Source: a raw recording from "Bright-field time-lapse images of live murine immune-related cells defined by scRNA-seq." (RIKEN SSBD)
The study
The depositors filmed single live mouse cells in bright field (Nikon Ti2-E, 20x objective), then isolated each with an automated cell picker and assigned its type by single-cell RNA sequencing. One set covers three cell lines (T cell, leukemia, hematopoietic progenitor); the other covers primary peripheral blood mononuclear cells (CD4+ T, CD8+ T and B cells).

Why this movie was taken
It is one of many in the blood-cell set, collected to pair live images with a sequencing-defined cell type; it was not chosen for a particular event. It shows one primary CD8+ T cell. No treatment, stimulus or control is recorded; medium, temperature and substrate are unknown. There are 30 frames, 1 min apart, 0 to 29 min. There is no fluorescent marker: grey level is optical contrast and depends on focus. It is a single focal plane, so height is not resolved. The field is 32 x 32 µm, enlarged 4x from 100 x 100 pixels (0.08 µm per pixel as shown), so fine detail is limited. Contrast is fixed; no frames were dropped or averaged. The crop appears re-centred on the cell in each frame (inferred), so travel across the dish cannot be read. Any other cell in view is of unknown type.

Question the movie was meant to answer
What do the shape, outline and bright-field texture of this CD8+ T cell look like over 29 min, and do they change?

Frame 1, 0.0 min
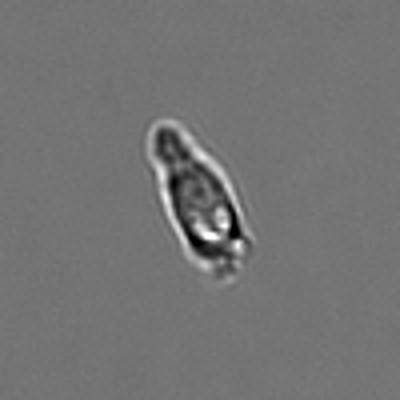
This CD8+ T cell is polarised rather than resting as a sphere: it stretches to about 14 µm by 5 µm, with different structures at its two ends. A circulating lymphocyte is mostly nucleus inside a thin rim of cytoplasm, wrapped by an actin-myosin cortex beneath a flexible, folded membrane. In migrating T cells generally, Rac-driven actin assembly pushes out a front while RhoA and myosin II squeeze the rear into a uropod, where the centrosome and most microtubules sit behind the nucleus (PMC2808253).

Here the cell narrows at a slight neck into a smooth, rounded lobe about 3 µm wide, while the broad body probably holds the nucleus. The opposite end is irregular, with small knobs. A smooth lobe on a neck opposite a ruffled end is a common uropod-and-front arrangement, but the knobs could instead be a uropod bearing membrane protrusions, blebs or attached debris. One still frame cannot say which end leads. Strongly refractile material inside the body near the irregular end may be clustered organelles or the lensing of a thick region; bright field cannot tell these apart.

The outline is continuous and the interior structured, as expected of an intact cell. With no recorded stimulus, the movie asks how stable this shape and texture are over 29 min.

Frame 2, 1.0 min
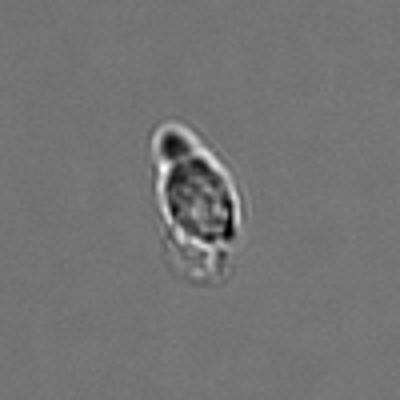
The T cell is crawling, with the irregular end in front and the small lobe behind. Judged against the faint fixed texture of the background, it has moved about 16 µm in a minute, slightly more than its own length, almost exactly along its long axis and away from the lobe. That makes the lobe the trailing end and a probable uropod. A current could carry a loose cell, but would not by itself explain travel along the cell's own axis.

Both ends are remodelled on the way. The dense body has become shorter and more oval, and the lobe has rounded up into a compact, uniformly dark cap behind a sharper constriction. Local cortical actomyosin tension probably sets that neck, perhaps with the stiff nucleus just ahead of it. At the leading end, the knobs have given way to a broader, low-contrast zone about 3 µm deep, crossed by a ridge: thin, folded membrane, probably an actin-driven lamella. Attached debris alone is now less likely.

The strongly refractile patches have faded into a mottled interior. Organelles may have shifted, but a change in cell height or focus could do the same.

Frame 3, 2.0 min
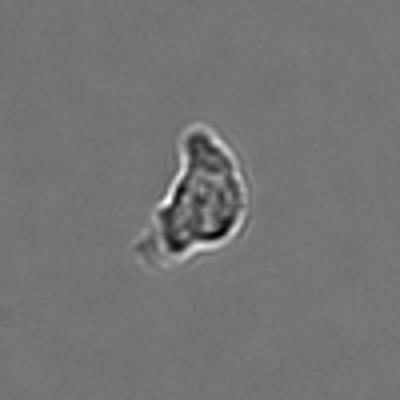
The T cell keeps crawling, another 13 µm with the lobe trailing, while its front bends to one side as if steering. The thin, folded membrane no longer spans the leading edge; a narrower veil, about 2 µm deep, now sits to one side, roughly 60° off the path just travelled, and a dense shoulder of the body bulges toward it. The flanks on either side of that shoulder are indented. A plausible reading is that actin-driven protrusion was lost across part of the front and persisted or regrew at one corner, with cortical contraction pushing cytoplasm in behind it. Whether the cell follows this corner cannot be told from its path so far.

The trailing lobe has lost its sharp neck and merges with the body as a tapered, textured tip. Its constriction was therefore transient, probably because local actomyosin tension eased or its contents moved, although a tilt could also hide the neck.

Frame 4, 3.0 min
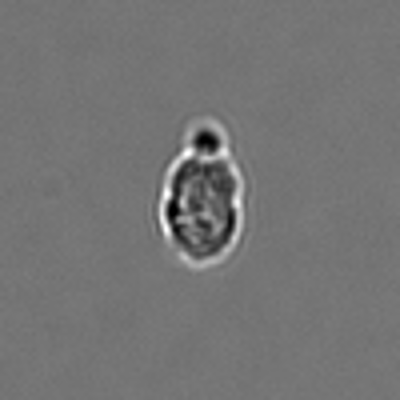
The T cell has turned toward its side veil and then streamlined into a compact, nearly symmetric oval, about 9 by 6 µm, with one small lobe directly behind. Its path over this minute, about 11 µm, swung some 35° to the side where the veil stood, so that protrusion probably steered the cell. The thin veil and the shoulder behind it are both gone. Since the body moved about its own length, it may have flowed into or past the veil rather than pulled it back; retraction, or membrane folded under the cell, would look the same at one frame per minute.

At the rear, the tapered tip has again become a compact knob behind a sharp neck, much as at 1 min. Its return in the trailing position suggests a lasting uropod that alternately contracts and relaxes. Its strong darkness fits a rounded lobe lifted out of focus, as uropods often are, rather than necessarily denser contents.

Shallow paired dents cross the mid-body, perhaps a contractile band or the cortex moulding around the nucleus, which bright field cannot resolve.

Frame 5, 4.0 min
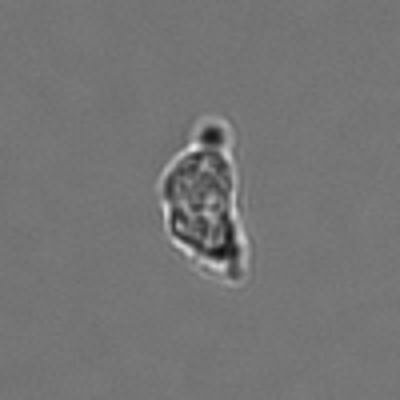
The T cell has made one of its fastest advances so far, about 17 µm in the minute, and has a new protrusion at its leading pole, opposite the knob. One corner of the body is drawn into a point, with a thin veil reaching about 2 µm beyond the dense cytoplasm and tapering along the slanted base. Renewed actin assembly at that corner is the likely cause, so the smooth oval at 3 min was a streamlined phase between visible protrusions rather than a return to rest. Because the point leads, a tether left on the substrate, which should trail, is less likely.

The knob kept its place directly behind the body, though it looks slightly smaller and paler, perhaps from a small change in height. A labile leading pole and a steadier trailing one are what a front and a uropod should look like.

The mid-body dents are now unequal: one flank keeps a shallow notch while the other curves smoothly toward the protruding corner. That makes a symmetric contractile ring less likely than cortex bending around the nucleus or local tension.

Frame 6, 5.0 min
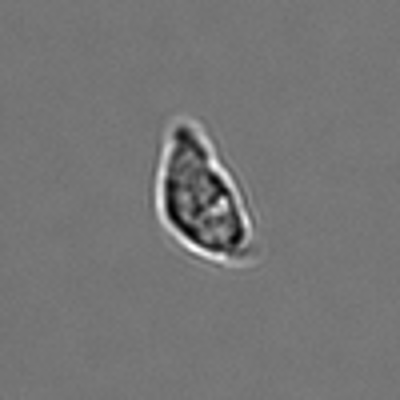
The T cell has reopened the junction between its trailing knob and body, and now moves as a continuous wedge, wide in front and tapered behind, having covered about 14 µm. The sharp neck is gone; one flank keeps a shallow notch about 3 µm from the tip, while the opposite flank is smooth. This is the second switch from knob to taper, after the one at 2 min, which supports a lasting uropod whose neck tension rises and falls. Cytoplasm probably moved between the two compartments once the neck eased, although a tilt that brought the lobe down into focus would look similar.

At the front, the drawn-out point has shortened and the base has rounded, leaving only a faint veil at the same corner. The long axis and the path have both swung slightly toward that corner, as if the body were filling in behind a thin front; this is steering, not simple rotation on the spot.

The mid-body notch on the smooth flank has disappeared, so that dent was transient too.

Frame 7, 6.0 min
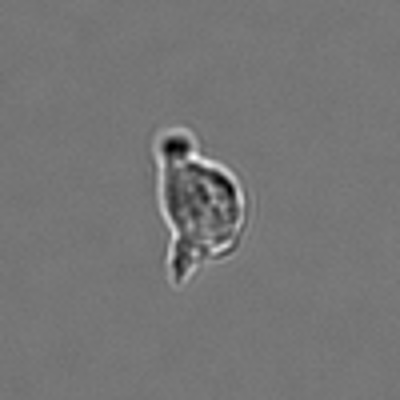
The T cell has opened a second protrusion site at its leading side while still travelling, about 14 µm in this minute. Its path bent a little toward the earlier corner veil, but that corner has now rounded into a thin ledge. A pointed, textured projection, about 3.5 µm long and 2 µm wide at its base, extends from the other side of the front, some 40° off the path just taken. Local actin assembly probably drove it out, with cytoplasm following, since it looks denser than the veils. Membrane stretched from an adhesion would also give a notched base and sharp tip, but should trail rather than lead. One fixed corner front, as suggested at 5 min, does not fit; the front relocates within a stable direction of travel.

At the rear, the dark knob has re-formed a third time. Its constriction is one-sided, on the same flank as the 5 min notch, so asymmetric cortical tension is more likely than a full ring. That flank now bulges as the body rounds, perhaps because the nucleus has been displaced toward it.

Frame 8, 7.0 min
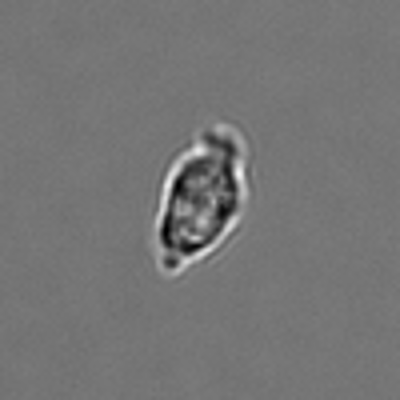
The T cell has turned toward its pointed projection: over this minute it moved about 14 µm along a path swung roughly 40° to that side, closely matching where the projection pointed. The projection itself has shrunk to a dark bead about 1 µm across at the leading corner, and the body has drawn out into an oblique oval aligned with the new path, its bulging flank flattened. The body probably flowed forward into the projection as the front moved on, so its shortening is not evidence that protrusion failed. The bead could be leftover cytoplasm, a small bleb or the tip of the protrusion.

The trailing lobe has shifted to the other flank and lost its compact, dark form, now appearing as a paler, folded cap about 3 µm wide. Its sharp notch has switched sides with it, yet the lobe still lies directly behind the new direction of travel. A flexible uropod swinging into line as the cell turned, with its neck relaxing, explains this better than rolling.

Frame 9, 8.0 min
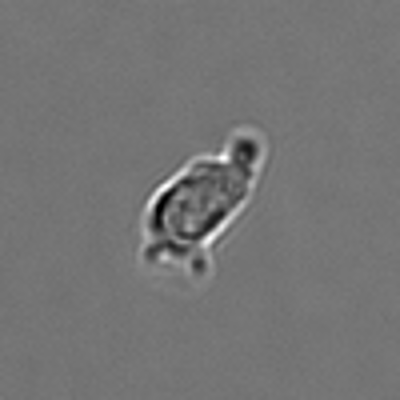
The T cell has spread a new thin, folded zone across its front while advancing about 16 µm. A sinuous ridge now crosses membrane about 5 µm wide and 3 µm deep, ending in a small knob at one corner, with a separate bead about 1 µm across at the other. It faces the direction of travel and resembles the broad zone at 1 min, so actin-driven ruffling at the leading edge is the likely cause; trailing membrane held on adhesions would lie at the other end. Whether either knob is the 7 min bead cannot be told at one frame per minute.

The trailing lobe has rounded from a folded cap into a dark knob about 2 µm wide, its fourth compact appearance. Its notch remains on the flank adopted at 7 min. The lobe still trails the body closely, which supports a persistent, flexible uropod.

Within the body, a smooth oval contour now stands out beside the ruffled zone, possibly the nucleus as the cytoplasm around it thins; a focus shift could also reveal it.

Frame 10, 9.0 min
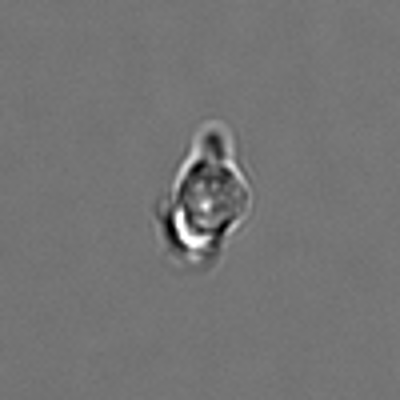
The T cell has gathered its spread leading edge into a compact rim while still advancing about 13 µm, and the body has shortened into a rounder form about 6 µm across. A strongly refractile crescent, roughly 4 µm long, now hugs the front of the body, with a dark band outside it and only a faint fringe beyond. Thin membrane has probably curled up or been caught up by the body into a thicker fold. A front tilted out of focus could produce the same strong contrast, so this need not mean added cytoplasm. Neither bead remains distinct, which fits absorption into the fold, though they may simply be hidden.

The trailing knob persists but has stretched into a finger nearly 3 µm long, directly behind the body with a neck pinched on both flanks, as a flexible uropod dragged by a moving cell might be.

The smooth inner contour also persists, rounder now, making the nucleus a somewhat better candidate. A small bright spot within it may be a vesicle or lensing.

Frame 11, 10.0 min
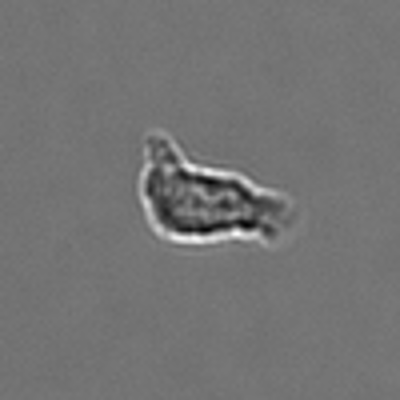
The T cell is beginning a turn, stretching about 12 µm from a blunt rear to a thin, forked front on its side. Over the minute it moved about 10 µm on a path already bent some 30° toward that side, but the fork, two short prongs with faint membrane between them, points a further 60° away. The refractile fold is gone from the old leading pole, which is now smooth and rounded. Actin assembly probably stopped at the old front and opened a new one on the flank, with cytoplasm following. Two prongs may be competing pseudopods; elsewhere, splitting and choosing between pseudopods is a known way for amoeboid cells to turn (PMC12088397).

The finger persists, about 3 µm long, but now sits at a corner of the blunt end, sharply angled to the body. It is still roughly behind the path just travelled, so the uropod has not yet caught up with the turning body. It has become pale and granular, suggesting it came down into focus.

The smooth inner contour has disappeared into elongated mottling. Either the nucleus deformed with the body or the contour was partly a focus effect, so its identification as nucleus is weaker.

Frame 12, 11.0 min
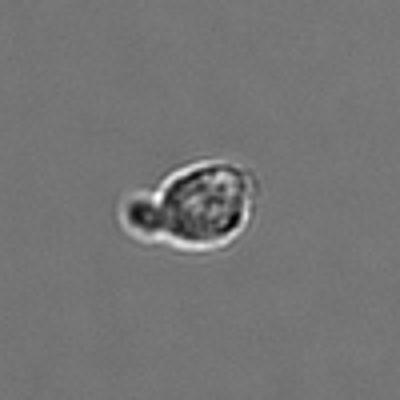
The T cell has completed its sharpest turn so far. Over this minute it moved about 11 µm almost where the fork pointed at 10 min, some 75° from its previous path, so the new front did steer it. Both prongs are gone, leaving a body about 7 by 6 µm with only a slight fringe at the leading pole. Because the cell advanced roughly its own length in that direction, the body probably flowed into the fork; simple withdrawal does not fit. A dense patch at one corner of the front may be gathered membrane, or just a thicker edge.

The angled finger has been replaced by a dark, compact knob about 3 µm long, directly behind the new direction of travel. The simplest reading is that a flexible uropod swung into line behind the turned body and rounded up for a fifth time, rising partly out of focus. A current carrying the cell would not explain a body and rear that re-align with each turn, which strengthens active crawling.

The body is round again, but the smooth inner contour has not clearly returned. Nuclear stretching alone therefore explains its loss poorly, and a focus effect gains ground.

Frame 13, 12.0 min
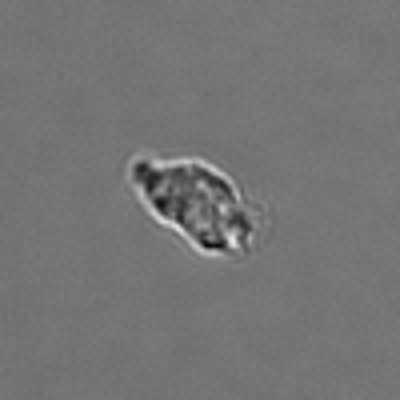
The T cell has stretched again to about 12 by 5 µm with a new folded protrusion at its front, after one of its slower advances, about 8 µm in the minute. A low-contrast zone about 2 µm deep, crossed by a dark ridge and a strongly refractile patch, has replaced the nearly smooth edge, with a faint fringe beyond. It lies in line with the path, so renewed actin assembly probably pushed out thin membrane that ruffled. The path has swung back about 28°, undoing part of the sharp turn. The dense patch persists beside this zone, so it is more likely local thickened cortex or gathered membrane than a passing focus effect.

The trailing knob has shrunk to a dark tip about 1.5 µm wide on a broad shoulder, with its deep notch largely gone. As its neck tension eased, its contents probably moved into the body, where new dark patches lie nearby, though tilt could shorten it too. Front and rear again lie on one axis with the direction of travel, as a migrating T cell should. A shallow dent along one flank may mark cortex bending around the nucleus.

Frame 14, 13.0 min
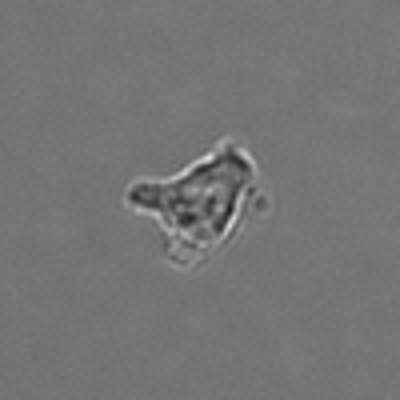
The T cell has broadened its front into two corners while moving about 11 µm, giving a three-cornered shape with the uropod as the third point. A pale, folded veil, about 3 µm wide and 2.5 µm deep, leaves one front corner some 60° off the path; the other front corner is blunt with a small peak. The 12 min folds are no longer at the leading edge, probably overtaken by the body or pulled back as actin assembly shifted to new sites. Widening of the front is a regular phase in migrating T cells in collagen (PMC9090490), but one frame a minute cannot show such a cycle here.

The knob has lengthened into a granular finger about 3 µm long, as at 10 min, consistent with cytoplasm re-entering a flexible uropod that now lies closer to focus. It lies about 40° off the line directly behind, so the rear is again lagging a change of direction.

Two beads, each about 1 µm or less, sit just outside the smooth edge between the two front corners. The bigger bead's spot on the dish was empty a minute earlier, so debris already stuck there is unlikely. Membrane blebs or remnants on fine, unresolved tethers fit better; no connection is visible, so shedding is unproven.

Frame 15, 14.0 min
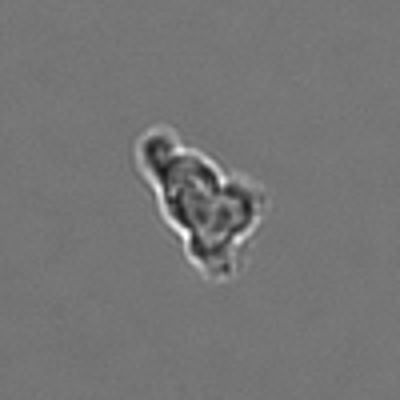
The T cell has drawn its corners back into one long axis, about 13 by 5-6 µm, advancing about 11 µm between the two front corners seen at 13 min rather than following either. Its front is now split into two competing protrusions. One is a rounded, dark-rimmed lobe about 3 µm wide, set off by a sharp notch and edged by a faint fringe. The other is a thin, pale tip about 2 µm deep containing a dark dot. They lie to either side of the path. The lobe probably filled with cytoplasm where the cortex yielded, as in a bleb, or behind new actin assembly at the fringe; the tip could be new membrane or what remains of the 13 min veil.

The finger has shortened into a dark, hooked knob, notched on one flank and again nearly in line behind the body. This repeated lag and realignment supports a flexible uropod following a steering cell.

A smooth inner arc has reappeared near the knob, perhaps the nuclear edge or focus. The 13 min beads were not left behind as separate objects on the dish. A faint speck touches the lobe's fringe; whether it is one of them, now contacted or reabsorbed, is unresolved.

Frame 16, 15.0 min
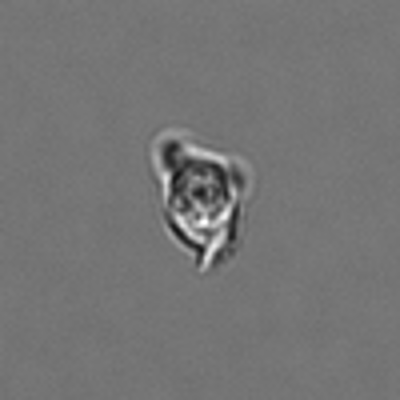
The T cell has travelled about 14 µm on a path bent slightly toward its pale tip, so that protrusion appears to have won over the lobe, while the main body rounded to about 5 µm across. The dark-rimmed lobe has shrunk to a small, blurred cap on one flank, so most of its contents probably returned to the body. That fits a retracting bleb, but also a stalled actin-driven lobe or one that tilted upward.

The pale tip has become a tapered wedge about 3-4 µm long, with a strongly refractile ridge running to its point. Membrane here is probably pleated, ruffling behind new actin assembly; a sheet pulled taut from an adhesion is less likely on the leading side. Its edges show contrast opposite to the body's, suggesting a different height rather than denser material.

The knob stays dark and compact, directly behind the direction of travel. A round contour encloses the mottled interior, but whether it is the nucleus or the rounded body's edge is unclear. The speck is no longer distinguishable.

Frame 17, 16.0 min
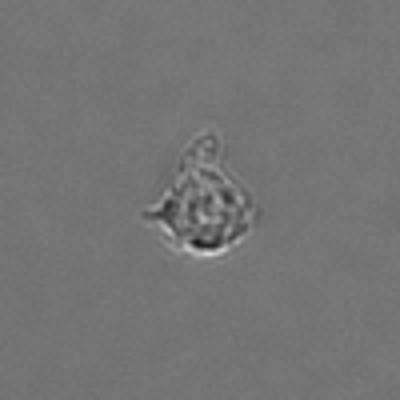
The T cell has kept its course, moving about 16 µm, and gathered its cytoplasm into a broader body, about 7.5 µm across. The wedge is gone, leaving a smooth, curved leading pole with a dark, bright-rimmed edge about 3 µm long; the body may have flowed into it or cortical tension may have drawn the pleats back. A fine spike about 1.5 µm long now tapers from a triangular base on one flank, well off the direction of travel. It could be a new actin-rich protrusion or membrane held at an adhesion as the body passed. Only a faint trace remains at the opposite flank, near the former cap.

The dark knob is now a pale, granular lobe about 3 µm long, on the trailing side, which again fits a flexible uropod. Contrast fell across the whole cell at the same time. The outline covers less area than a minute ago, so flattening and spreading is unlikely; a change of height or focus fits better. My earlier idea that cytoplasm refills the finger is therefore less secure. The round inner contour disappeared too, weakening its reading as the nucleus.

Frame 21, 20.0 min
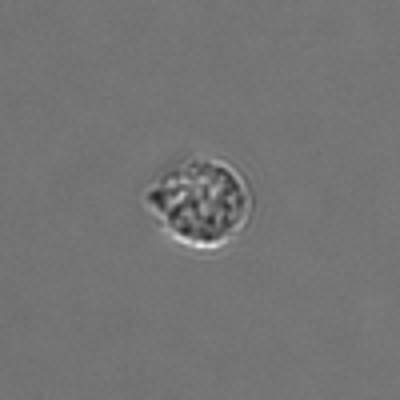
The T cell has lost its visible two-ended shape, yet it kept travelling. The granular lobe was drawn in or hidden within the first minute, leaving an oval with at most a shallow cap at 18 min and a smooth arc by 19 min. Over the same four minutes the cell covered about 15 µm, then 9-12 µm in each further minute, still in broadly its former direction. Loss of rear tension with the lobe's contents returning to the body is one cause; a uropod folded above or below the body is another. In other work the uropod of a migrating T cell can vanish for a time while its rear stays recognisable as the smooth side (PMC9090490). Continued travel suggests that front-rear function outlasted the shape, although a weakly held round cell could also be carried by a current.

Small protrusions continued near the flank that bore the spike. A thin veil appeared there, shrank to a small fringe, then spread again to about 3 µm at 19 min before giving way to the present short, dark cone. Most of these point well to the side of the path, so they are poor candidates for the driving front. Side ruffles or membrane held at an adhesion would fit, as would a re-forming knob. The rounding is therefore not quiescence.

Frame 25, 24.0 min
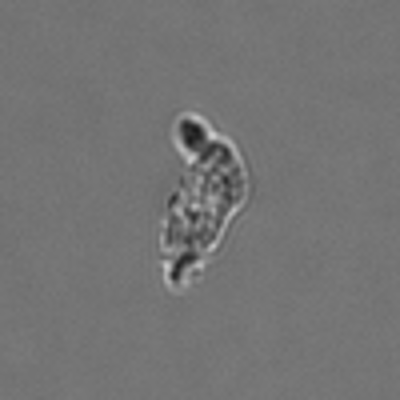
The T cell finished rounding up, almost paused, then rebuilt its two-ended shape and speed within about three minutes. By 21 min the dark cone was gone and no protrusion was visible on a near-circular body about 7.5 µm across. That body is wider than the elongated cell, so true rounding under cortical tension is more likely than simply viewing an upright cell end-on. It had still moved about 9 µm in reaching that state, but advanced only about 3 µm in the next minute, its slowest step so far.

At 22 min the cell had stretched to about 14 µm, with a small folded protrusion at its leading pole. It then moved about 11 µm. At 23 min the body had shortened; a dark lobe had emerged on the trailing side and thin, frilled membrane spread from the leading flank. After another 14 µm the lobe is a necked knob about 2.5 µm wide directly behind, while a ridged protrusion caps the front of a bent body. Renewed actin assembly probably broke symmetry first, with rear contraction shaping the uropod afterwards.

The new axis points nearly the way the cell was heading before it rounded. Either some internal asymmetry survived as a memory of direction, or an outside cue or current set it again; nothing here separates these.

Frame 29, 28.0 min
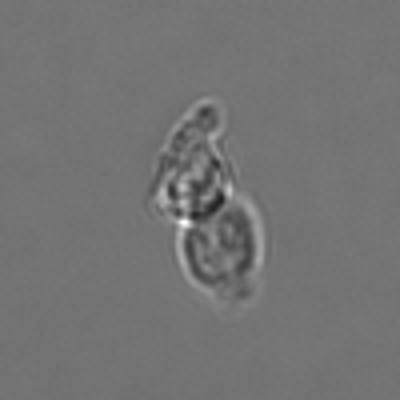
The T cell probably met another cell at its leading pole while crawling on with its rebuilt shape. It covered about 13-18 µm in each minute with the knob directly behind. At 25 min only a faint arc lay about 3 µm ahead of its front. A blurred outline lay against that pole at 26 min, a larger pale body overlapped it at 27 min, and an oval body about 7 µm across now abuts it, bearing its own small protrusion. The outlines at 25-26 min alone could be the T cell's own thin lamella, but the joint area now is about half as large again as the T cell's, so a second cell of unknown type explains it better. No clear cell lay ahead in view at 24-25 min, so it probably came from another height.

The second outline did not stay where it first appeared: its forward edge advanced about 15 µm a minute alongside the T cell. The two may be attached, crawling the same way, or carried together by a current.

The knob turned from dark and compact to pale and granular, and the T cell shortened from about 14 to 10 µm. A flank spike at 26 min was gone a minute later. A dark crescent now lines the contact-side pole, perhaps cortex gathered by the advancing body or pressed flat. Overlap at different heights would also distort contrast there, so adhesion or an immune synapse cannot be inferred.

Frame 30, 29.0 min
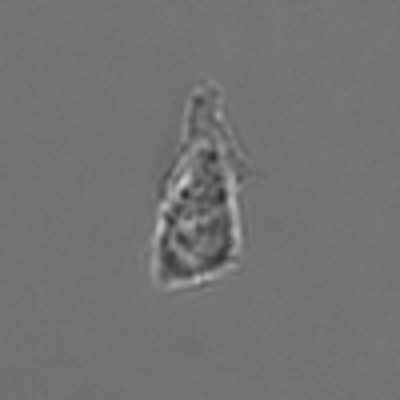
The T cell and its neighbour have travelled on together, about 13-15 µm in this minute along nearly the same course, and now appear to overlap along much of their length, probably because one crawled or slid over the other. Moving as a pair suggests they are attached, though a shared course or current would do the same. The boundary between them and its dark crescent are gone. A bullet-shaped body about 12 µm long, with a straight, sharp-cornered leading edge, instead lies within a fainter outline. Its arched end reaches the base of a pale stalk about 5 µm long, which trails the pair and is probably the T cell's uropod drawn out, and a thin membrane point projects from one flank. The pair still spans about 17 µm, so the neighbour leaving while the T cell spread is possible but less likely. Fusion is not needed to explain the lost boundary, and a synapse cannot be inferred.

Which outline belongs to the CD8+ T cell is now uncertain. Until this overlap it crawled about 325 µm from its start in 28 min, at about 13 µm a minute, while its shape changed almost every minute, with one full rounding and re-elongation. Its texture changed too, but focus and cell height make that harder to interpret.

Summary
This CD8+ T cell behaved as a fast, directed crawler that kept rebuilding its shape. Judged against the fixed background texture, it moved about 13 µm a minute and ended about 325 µm from its start after 28 min, on a fairly straight course. In T cells generally, actin assembly extends thin membrane at a front while actomyosin tension shapes a rear uropod; neither was labelled here. The cell began polarised, about 14 by 5 µm (0 min). Its leading end carried veils, ridges and prongs that were replaced nearly every minute (1-16 min), as the body advanced about a cell length. Several lay on the side to which it then turned, most clearly at 2, 6 and 10 min. The other end carried a lobe that alternated between dark knob, taper and pale finger; it trailed the movement, usually within about 20°, and lagged in turns, so it is very probably a uropod. The lobe was lost from view at 17 min, yet travel continued at about 9-15 µm a minute. At 21 min the cell was nearly round, about 7.5 µm across, and its next step was only 3 µm. It stretched again at 22 min, and by 23-24 min had a knob behind and its former course. A second cell of unknown type probably joined its front at 25-28 min; both moved on together and apparently overlapped at 29 min.

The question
The movie answers partly: clearly for shape and outline, poorly for texture. Through 28 min the outline changed almost every minute. It was elongated at 0 min, a tapered wedge at 5 min, forked with an angled finger at 10 min, compact with a pleated wedge at 15 min, near-circular at 21 min and two-ended again by 24 min. Texture changed from refractile patches (0 min) to coarse mottling (5 and 10 min), a ringed interior (15 min) and mostly lower-contrast, finer mottling from 16 min, but focus and cell height could explain much of this, so organelle or nuclear movement is unproven. The 29 min frame cannot be assigned to one cell. Shape and motility alone do not mark CD8+ identity: of two other CD8+ cells in the set, one crawled similarly at about 11 µm a minute and one stayed round and still, while a CD4+ and a B cell were rounder and moved about 3 and 5 µm a minute.

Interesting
1. The cell rounded without at first stopping, then rebuilt its uropod on the trailing side and resumed its course. Polarity may outlast visible shape as a memory of direction, as in other amoeboid cells (PMC7877599), or an outside cue or weak current may have set it. The travel is measured; the cause is a guess. Labelled myosin II, ezrin and centrosome in 3D, with flow tracers and ROCK inhibition, would test this.

2. Front protrusions often forecast turns. The clearest cases are the fork at 10 min and a 75° turn; others, such as the 13 min veil, did not. Competing actin sites could steer the cell, but one frame a minute cannot separate a retracted protrusion from one the body flowed into. Faster imaging with an F-actin reporter, on ICAM-1 versus a non-adhesive surface, would separate actin protrusions, blebs and adhesion-held membrane.

3. The neighbour moved with the T cell at about 15 µm a minute once it appeared. This could be attachment, a shared cue or a current. Contact is likely, a synapse unsupported. Differently labelled cells, 3D imaging and calcium and LFA-1 readouts would test it; sequencing should also be checked for a doublet if both were picked.

